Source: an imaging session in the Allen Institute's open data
# A motor cortex that pulses every 1.6 seconds, and pauses to drink

This mouse was meant to earn water by firing one chosen neuron. For the first half of the session she appeared to be learning well, and at one point she won 23 trials out of 24. Yet the chosen neuron was mostly quiet. Her upper motor cortex was producing a large, synchronous calcium event about every 1.6 seconds, and the glow of those events, helped by measurement noise, did much of the work of bringing her the water.

These events, called waves here, organised the local circuit. A few neurons often fired a fifth of a second after them. Drinking suspended the waves, and most of those neurons went silent with them. During trials, the chosen neuron fired most readily when the water was already close. The waves resemble an epileptiform activity known in related transgenic mice, so this may be a portrait of an abnormal cortex. Every measurement below comes from one session in one animal.

## The circuit and the task

Layer 2/3 of motor cortex is a network of interconnected excitatory neurons, held in check by local inhibition and driven by the thalamus and other cortical areas. The cell bodies lie in neuropil, a dense felt of axons and dendrites from cells near and far. When all excitatory neurons carry a calcium indicator, the neuropil glows too, and some of its light is counted with each cell body.

The mouse, a head-fixed seven-month-old female, expressed the indicator GCaMP6s in excitatory neurons (Slc17a7-Cre;Camk2a-tTA;Ai94). A two-photon microscope followed 27 hand-picked cells, 125 micrometres deep in primary motor cortex, about 19 times a second. Four minutes of rest preceded 77 trials lasting 18.5 minutes in all.

Each trial began with a tone. While the fluorescence of one cell, the conditioned neuron, exceeded a threshold, a water port stepped toward the mouse, faster for a brighter signal. Nine steps within ten seconds brought it into position, and a lick then released water. She earned 39 rewards. In published work with this task, mice improve over tens of trials, and the conditioned neuron's response roughly doubles while most of its neighbours change little (Daie and colleagues, 2026, preprint).

Signal sizes below are percentage rises over baseline fluorescence. The shared signal is the part common to the field, and a cell's own signal is what remains without it. A burst is a sharp rise of at least 40 to 50% in a cell's own signal, and a large burst exceeds 100%. Spikes themselves were not recorded, so weaker firing can go unseen.

## 1. The whole field brightens in nearly all-or-none waves

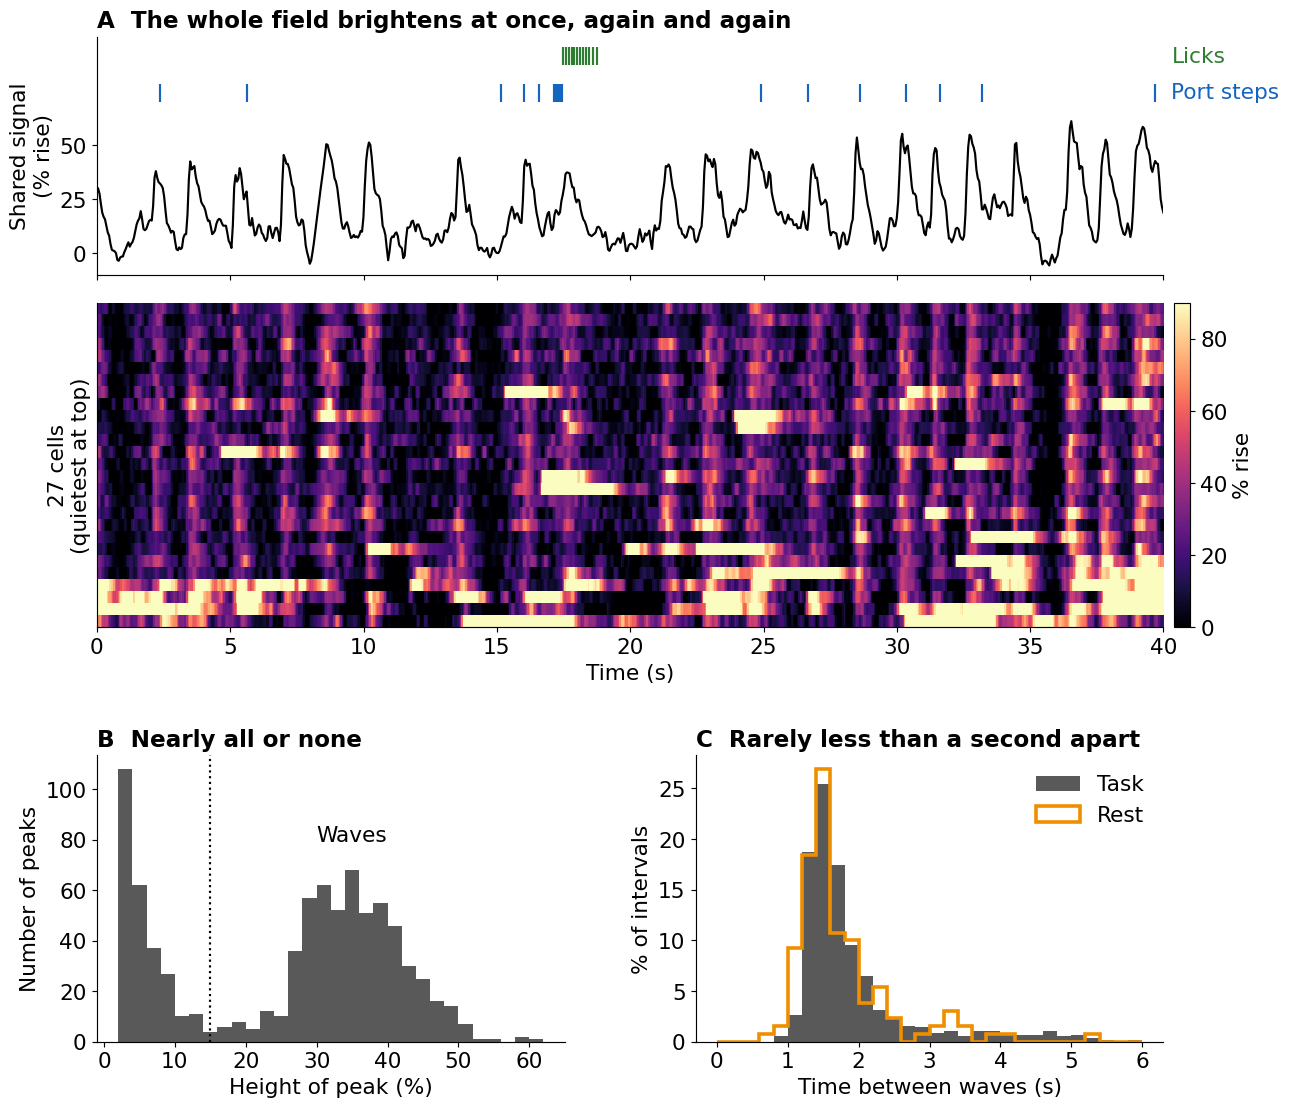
The field produced 567 waves during the task. In a typical wave all 27 cells brightened together, including cells that hardly ever burst. The shared signal rose in about 0.1 seconds and stayed above half its height for just over half a second. The median wave was 35% high, and half of all waves lay between 30% and 40%. A clear gap separated them from the small fluctuations in between.

The median interval was 1.6 seconds, and only about one in a hundred was shorter than a second. The task did not create this rhythm. At rest the waves had nearly the same height, 37%, and the same spacing. Brain movement, sampled about once a second, is a poor explanation: it accounted for at most 8% of the shared signal's variance, and the signal fluctuated no less when the brain was stillest.

Because even near-silent cells brightened by a similar fraction, the first jump of each wave probably comes mostly from neuropil. A fixed size and a minimum spacing suggest a regenerative event, in which excitation spreads until it triggers inhibition or depletes synapses, and the network must recover before it can ignite again. The source could lie elsewhere and reach this field through incoming axons.

Steinmetz and colleagues (2017) described events resembling interictal spikes, the brief discharges seen between seizures, in several GCaMP6 mouse lines. Those events were large and stereotyped, recurred 0.1 to 0.5 times a second, and had a refractory period of 0.5 to 1 second. They occurred occasionally in mice sharing this animal's driver genes or its indicator gene. The waves here, at 0.5 a second, fit the fast end of that description. Healthy cortex also fluctuates slowly during quiet wakefulness (Poulet and Crochet, 2019), and only an electrical recording could settle the matter. Their uniformity makes epileptiform activity my preferred reading. Genes are not the only candidate cause, since the mouse's cortex had received two injections, of unrecorded content, eleven weeks earlier.

## 2. Four neurons often answer a wave a fifth of a second late

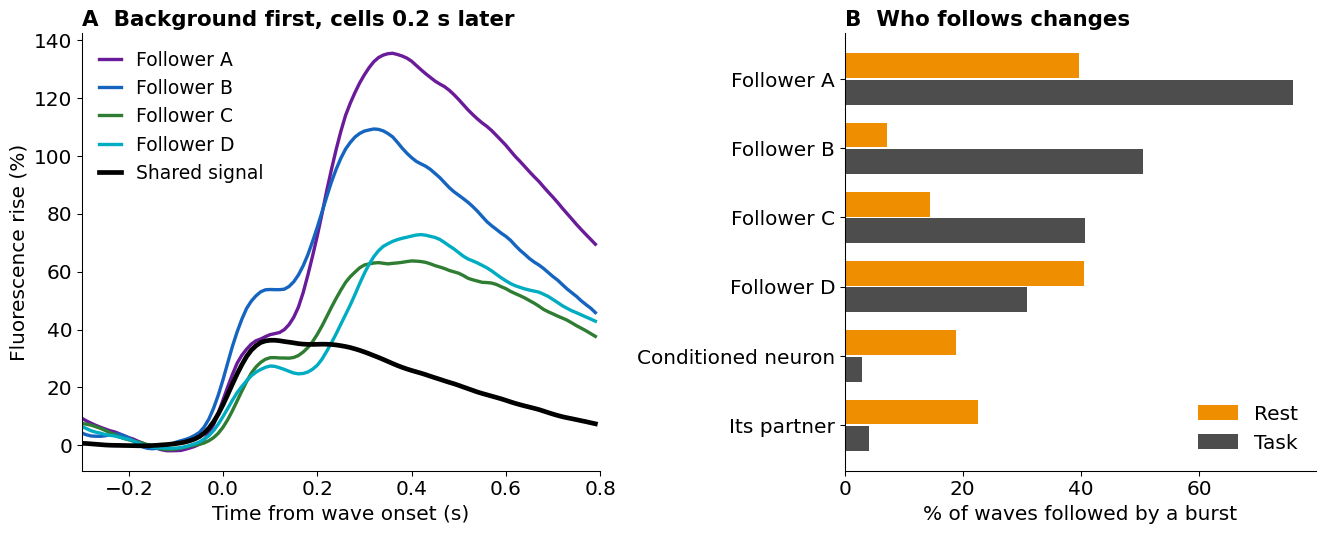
Most cell bodies added little to a wave, but four often did. These followers, A to D, burst after 76%, 50%, 41% and 31% of task waves. None of the other 23 cells did so after more than 12%.

The followers brightened in two stages. They first jumped with the rest of the field, then levelled off, then climbed again. The second climb was steepest 0.21 seconds after wave onset in A and B, 0.24 seconds in C and 0.26 seconds in D. Differences among the four are only about one imaging frame, but the delay common to them spans four or five. A sluggish indicator would give one smooth rise, so the plateau points to two separate episodes of calcium entry. These bursts come too late to be starting the waves.

The timing suggests a rebound. In anaesthetised rats, stimulating the motor thalamus makes motor cortex fire, fall silent and fire again after 200 to 300 milliseconds, a sequence attributed to thalamic neurons rebounding from inhibition (Kim and colleagues, 2026). Each wave here may likewise bring a volley of excitation, then inhibition, then a release in which the most excitable cells fire. That is a guess from timing, since neither inhibitory cells nor the thalamus were observed.

## 3. The waves persist from rest to task, but their followers change

Although the waves looked alike in the two periods, they recruited cells in different proportions. Follower B answered 7% of waves at rest and 50% in the task. A rose from 40% to 76%, and C from 14% to 41%. D changed little.

The conditioned neuron went the other way. It followed 19% of waves at rest and only 3% in the task, just when following them would have paid. One other cell, its partner, dropped with it, from 23% to 4%. The own signals of this pair were tightly correlated at rest (0.81) and less so in the task (0.50). Each sometimes burst without the other, which argues against their being one cell seen twice.

The conditioned neuron's withdrawal was already complete in the first two and a half minutes of the task, so gradual learning is an unlikely cause. It had followed waves in both halves of the rest period, although conditioned neurons are chosen for being active, which could exaggerate the drop. Recruitment also drifted within the task: B built up over the first few minutes, and C declined from 59% of waves at the start to about a quarter at the end.

A plausible mechanism is that each wave delivers a broad, fairly constant push, while slower inputs tied to posture or engagement decide which cells are near enough to threshold to respond. Because rest came only before the task, the effect of the task cannot be fully separated from the passage of time.

## 4. Drinking suspends the waves and silences three followers

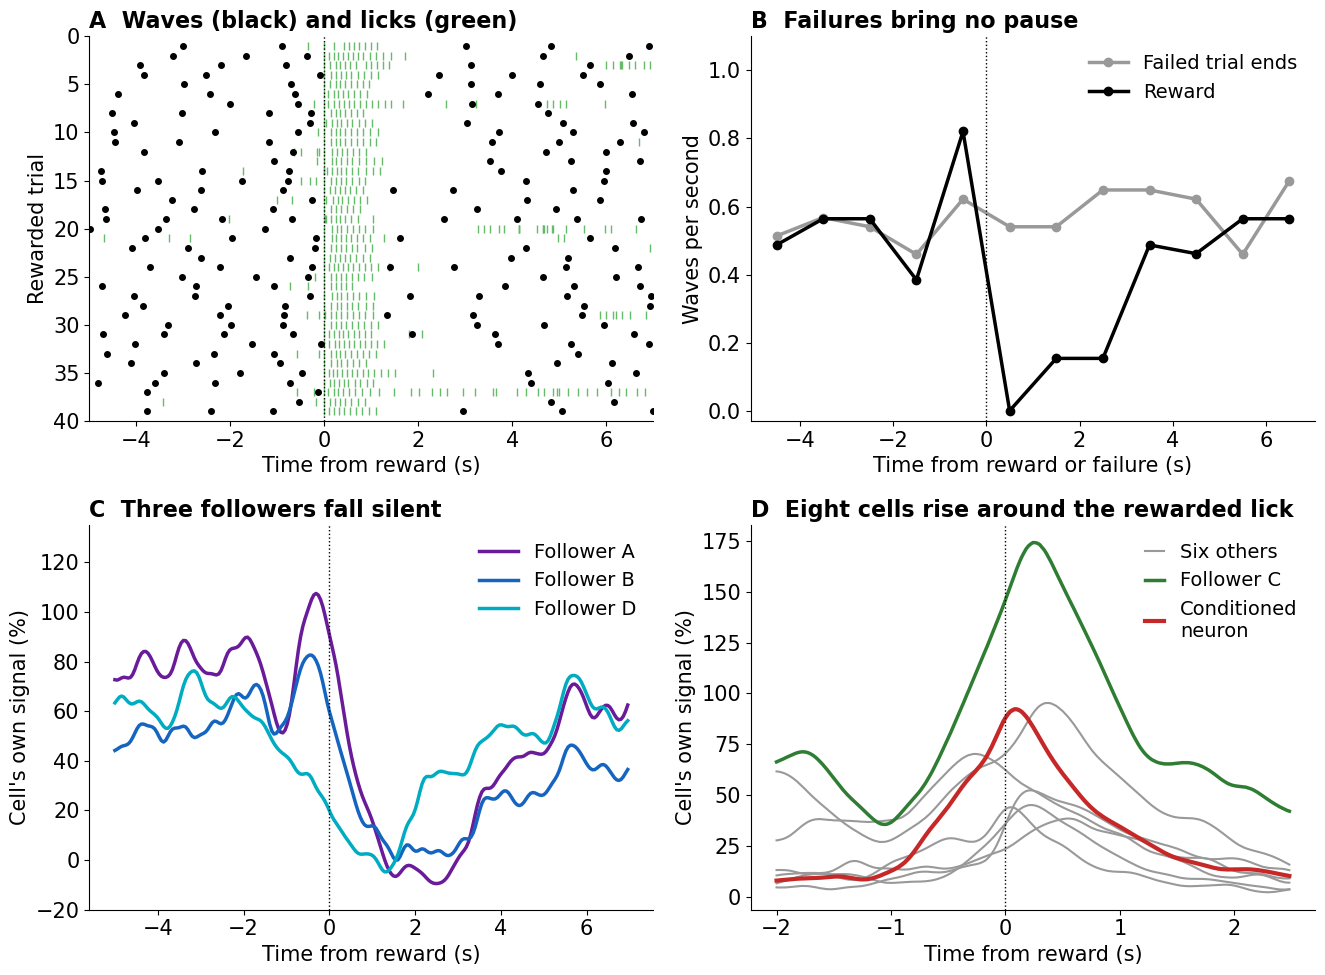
In the three seconds after the 39 rewards, the cortex produced 12 waves where about 60 were expected. None of a thousand random shifts of the reward times gave fewer than 44. The gap between waves that contained a reward lasted a median of 4.5 seconds. Gaps containing a port step on a failed trial, the starting tone or the end of a failed trial lasted the usual 1.6 to 1.7 seconds. The rig scheduled a blue light after every trial, failures included, so that light, if delivered, cannot explain the pause.

The pause outlasted the act. The mouse typically licked for one second, and the field glowed as she began, at about 30%, before dimming. The waves returned about 2.5 seconds after her last lick. Water may not be required. Five bouts of licking that released none also fell in long gaps, of 2.5 to 9.5 seconds, though four came soon after a reward. At rest, too, the waves twice stopped for eight seconds or more, once during that period's largest brain movement.

Followers A and B went quiet during the pause. Their own signals fell from averages of 79% and 53% to about zero. An observer unaware of the waves would call them reward-suppressed neurons. Yet the first wave after the pause recruited them at their usual rates, 82% and 49%. The simplest account is that they had lost their drive.

Follower D seems to need another explanation. Its signal began falling more than a second before the reward, and it answered only 4 of the 39 last waves before a reward, against its usual 31%. Something other than the pause, perhaps local inhibition as the mouse prepares to lick, turns this cell down in advance.

In sensory cortex, movement abolishes slow synchronous activity through thalamic input and acetylcholine (Poulet and Crochet, 2019). A similar shift of state could explain both the pause and its slow ending. Licking, swallowing and arousal cannot be told apart here.

## 5. Eight cells rise around the rewarded lick

Eight of the 27 cells, including the conditioned neuron, its partner and follower C, rose on average around the lick that released water. Their reliability varied widely: follower C burst at about four rewards in five, but three of the eight did so at only a fifth to a third. The average responses reached half height between 0.7 seconds before that lick and 0.1 seconds after it. The conditioned neuron was among the earliest, at 0.4 seconds before, although the task partly forces this by letting its bursts trigger the reward. Follower C, the strongest responder, came at 0.2 seconds before. The uncertainties of neighbouring cells overlap, so this is a loose order and not a fixed sequence.

The group did not need the conditioned neuron. On the 17 rewards at which that cell had no burst, five of the other seven responded about as strongly as usual. Ordinary port steps on failed trials evoked little in any of them. Two, including follower C, also responded at trial start, when the tone sounded and the port withdrew.

These cells probably carry the sensation of the approaching port or the movement made to meet it. The mouse was clearly anticipating its arrival: her rewarded lick came a median of 0.09 seconds after it, and on 15 of the 39 trials her tongue had touched the port already. Activity before the reward may therefore accompany a movement that is under way.

## 6. Waves and noise together earned most of the early rewards

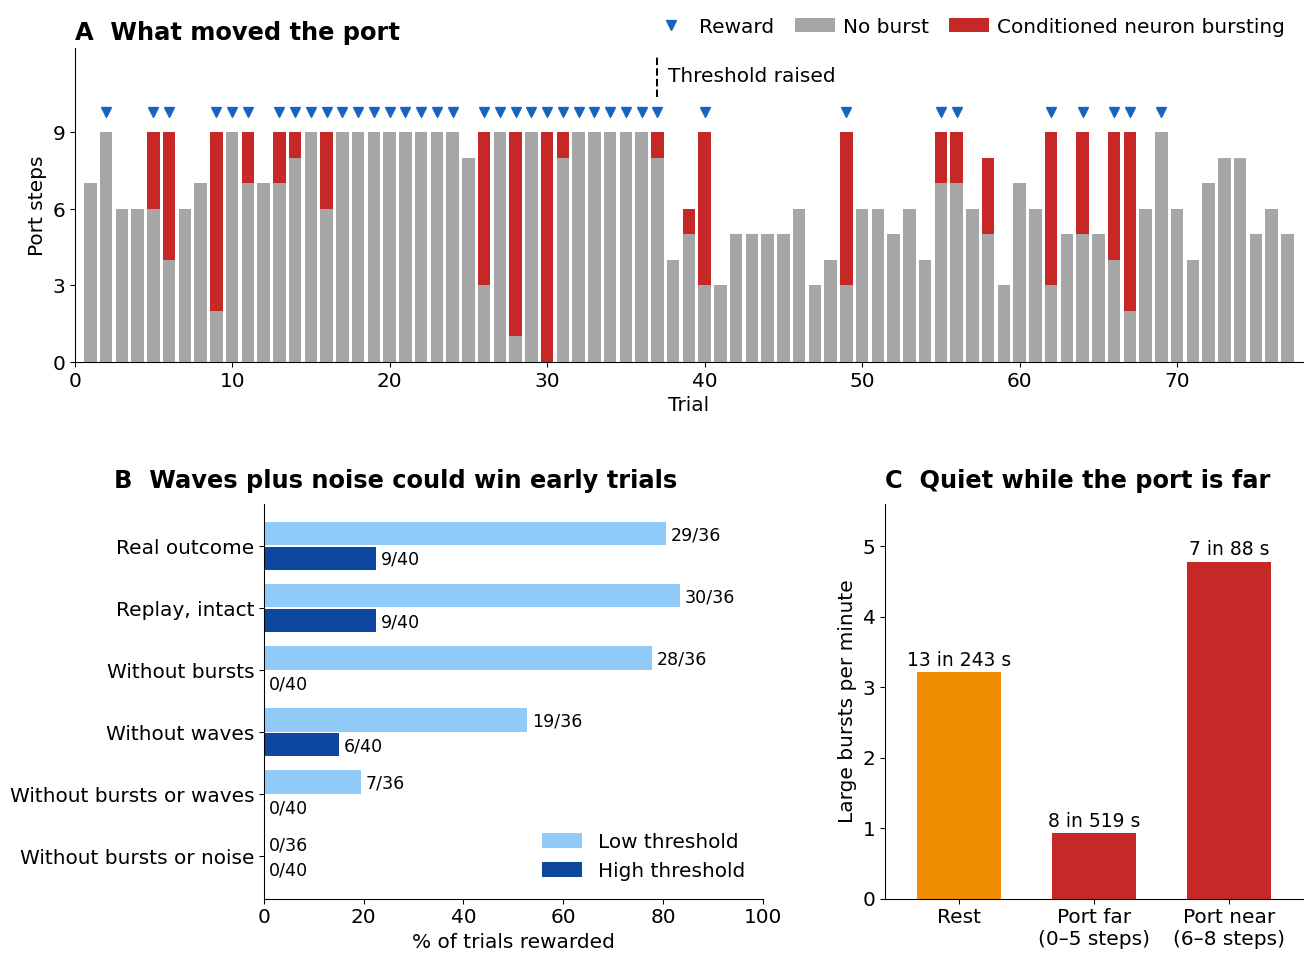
For the first 36 trials the threshold sat about 28% above the conditioned neuron's baseline. A typical wave added 27% to that cell's fluorescence, and noise added or removed about 15% from frame to frame. The threshold could thus be crossed without any burst.

Over the session, only 17% of port steps came during the neuron's bursts, or 28% if weaker rises are counted. Of the steps without a burst, 65% fell within waves, which occupied 38% of the time. On 18 of the 29 early rewards, no step came during a burst.

Replaying the recorded fluorescence through an approximation of the port's rule reproduces 73 of the 77 outcomes and shows what each ingredient was worth. With the bursts removed, the neuron would still have won 28 of the first 36 trials, against 29 in reality. Without the waves it would have won 19, and with neither, 7. Waves alone, stripped of noise, would have won none. They lifted the signal to the threshold and noise carried it over; a steady glow of the same average brightness would have served almost as well. Three rarely active neighbours, scaled to the same brightness, would each have won 25 to 33.

The threshold was raised by about a quarter during trial 37, and success fell to 9 of the remaining 40 trials. Now the neuron's firing mattered. Eight of those nine rewards involved a burst, and the replay without bursts wins none. Even this is weak evidence of control, since the three stand-in cells would have won 5 to 9.

The early improvement, from 6 of the first 12 trials to 23 of the next 24, owes much to a slow brightening. Large bursts barely changed, from 1.8 to 2.1 a minute, but the neuron's baseline crept up by 7% toward the fixed threshold. Holding that baseline steady removes most of the gain in port speed and leaves 17 wins of 24. Nearly every cell brightened over this period, which suggests drift of the tissue or a general change of state. But the conditioned neuron brightened about twice as much as the typical cell, and removing only the common part leaves 21 wins, so a small rise in its steady firing remains possible.

Under the higher threshold its large bursts did not become more common, running at 0.9 a minute. This session shows no convincing learning. One possible reason is that rewards arriving without bursts gave the circuit little information about which cell mattered.

## 7. During trials, the conditioned neuron bursts most when the port is near

Twenty of the neuron's 26 large bursts in the task began in the 1.2 seconds before a reward. That looks like command, but influence seems to run in the other direction too. Five began just as the port arrived, apparently too late to have brought it. Those five aside, the neuron produced 8 large bursts in 519 seconds while the port had made five steps or fewer, or 0.9 a minute. Once the port had made six or more, it produced 7 in 88 seconds, or 4.8 a minute.

This fivefold difference survives allowing for time within the trial or the phase of the waves (p < 0.01 for each). It rests on few bursts, however, and five of the seven belong to the low-threshold period. Judged by the port's position a full second earlier, before a burst could have moved it, the difference is nearly fourfold but statistically marginal.

The neuron is not simply a detector of the port. Many rewards came with no burst, and at rest it produced 3.2 large bursts a minute. The distinctive thing may therefore be its quietness while the port is far away. It had no detectable response to the starting tone, as expected of a cell chosen for this task.

In the published task, a pole on the port lets the whiskers sense its approach (Daie and colleagues, 2026). My guess is that this neuron takes part in the mouse's reaction to that approach. Waves and noise bring the port most of the way, the mouse gets ready to lick, the neuron fires, and its burst sometimes finishes the journey.

## What this cortex shows

In this mouse, upper motor cortex alternated between two conditions. While she waited, it pulsed, and a small, changeable set of neurons fired in the wake of the pulses. When she went for the water, a largely different set fired and the pulsing stopped for several seconds. The reward responses of individual cells, and much of the animal's apparent skill, make sense only against that alternation. How common such waves are in this mouse line, and whether they hinder learning in themselves, one session cannot say.

